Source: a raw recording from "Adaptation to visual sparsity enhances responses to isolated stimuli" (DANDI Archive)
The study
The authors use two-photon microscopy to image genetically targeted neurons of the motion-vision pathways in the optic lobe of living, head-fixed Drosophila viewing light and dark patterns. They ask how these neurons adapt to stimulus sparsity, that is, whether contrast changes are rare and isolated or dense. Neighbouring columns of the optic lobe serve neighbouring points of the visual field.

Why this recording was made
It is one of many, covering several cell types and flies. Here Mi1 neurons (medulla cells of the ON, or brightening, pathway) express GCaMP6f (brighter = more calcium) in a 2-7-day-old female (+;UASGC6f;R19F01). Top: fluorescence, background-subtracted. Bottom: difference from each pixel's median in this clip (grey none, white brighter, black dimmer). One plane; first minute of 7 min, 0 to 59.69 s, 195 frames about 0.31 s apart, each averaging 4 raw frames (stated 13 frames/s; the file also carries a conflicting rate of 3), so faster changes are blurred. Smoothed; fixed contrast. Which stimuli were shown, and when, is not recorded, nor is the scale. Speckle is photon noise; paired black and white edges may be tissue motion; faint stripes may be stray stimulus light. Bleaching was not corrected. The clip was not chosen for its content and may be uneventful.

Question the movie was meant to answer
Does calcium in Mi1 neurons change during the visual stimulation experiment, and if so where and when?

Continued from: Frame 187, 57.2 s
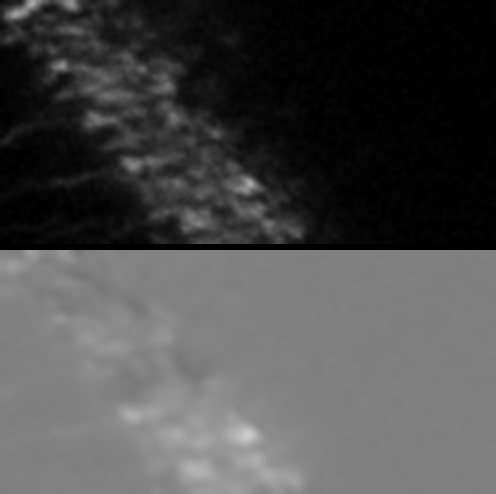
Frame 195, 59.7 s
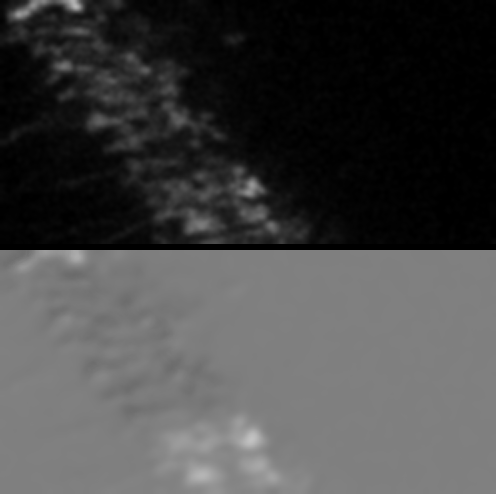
Mi1 calcium goes from the row-wide response to near-single-cell responses, then to a cluster of lower columns. The residue falls by 57.5 s. At 57.8 s the branched midway arbor and its linked strand on the neurite side light up together, fade by 58.2 s and light up again at 58.5 s, each time within one 0.3 s step. They fade over 58.8-59.4 s, as expected if small brightenings briefly released one band-spanning Mi1, or two neighbours, from L1 inhibition. Columns above brighten weakly at 59.1 s.

The lowest columns rise at 59.4 s, and those just above them join by 59.7 s. This could be another local brightening or the start of a sweep, but the clip ends first. It comes about 3 s after the row-wide rise, some 2 s earlier than the six-second beat predicts for a lower-first sweep, and has no clear counterpart 24 s before. The same midway arbor was also active alone at 34.5 s, but not at the time matching 57.8 s, so one coincidence does not make the local responses part of the cycle.

Across the minute, Mi1 calcium changes repeatedly, both row-wide and column by column. The regular row-wide sweeps are probably visually driven, though stimulus timing is unknown; the cause of the local responses stays open.

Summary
Each Mi1 cell serves one medulla column and so one point of the fly's view. In other work, rising light lifts L1's glutamatergic inhibition, with GABA also contributing (PMC6845231), and Mi1 depolarises and excites T4; GCaMP6f reports the accompanying calcium.

Mi1 calcium here switched between shared and local responses, most lasting about a second. After a simultaneous row-wide rise at 4.3 s, as a broad luminance step could produce, the row responded about every 6 s: at 7.7, 13.2, 20.0, 25.5, 32.0, 37.8, 44.3, 49.8 and 56.3 s. The order alternated. Upper columns led by 0.3-0.4 s at 7.4, 19.7, 31.7, 44.0 and 56.0 s; lower columns led, by up to 0.6 s, at 12.9, 25.1, 37.2 and, less clearly, 49.3 s. Bright edges or bars crossing the view in alternating directions would do this. Between them, single arbors or small groups responded alone, notably at 30.5, 33.2-33.5, 34.5 and 43.1 s. A lower cluster was active when the clip ended. Neurites changed with their arbors, and by similar proportions. Baseline did not fall steadily after the first seconds, so bleaching explains little.

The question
Yes, Mi1 calcium changes repeatedly, in the whole band of arbors and in neurites. The movie answers where and when clearly. The regular beat and reversing order point strongly to visual drive, and sweeps that alternate in direction also occur in recordings of Mi1 and Tm2 from other flies, but proof needs the missing stimulus timing. Frames at 13.2 and 37.5 s show lower-first sweeps, 31.7 and 56.0 s upper-first ones, and 30.5 s one arbor active while the rest stay low. Motion may account for fine paired edges, but not these responses. Adaptation to sparsity cannot be judged without knowing which epochs were sparse or dense.

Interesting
1. The row-wide responses form a cycle of about 24.3 s with four steps of about 6 s. Their spatial patterns match well at 24.3 s and much less at 12 s, as four edge directions in turn could produce. Confidence in the rhythm is high, in its cause moderate. The stimulus log, all 7 minutes and recordings in darkness would test it.

2. The local responses between sweeps do not follow that cycle: quiet-period patterns 24.3 s apart hardly resemble each other. They could reflect non-repeating small stimuli, eye movements or spontaneous activity. Neighbours do not dip reliably when one arbor responds, so the movie gives no clear sign of surround inhibition. Single-column and annular stimuli, a uniform grey screen and darkness would separate these.

3. Single arbors span the band as units: the two halves of each rise and fall together even apart from the row, and neurites brighten with the arbors they join, clearest at 33.2-33.5 s. Depolarisation may spread along the axon and open calcium channels there; the coupling is fairly certain, the mechanism is not. Sparse labelling with faster imaging, voltage imaging and calcium-channel knockdown would test this.

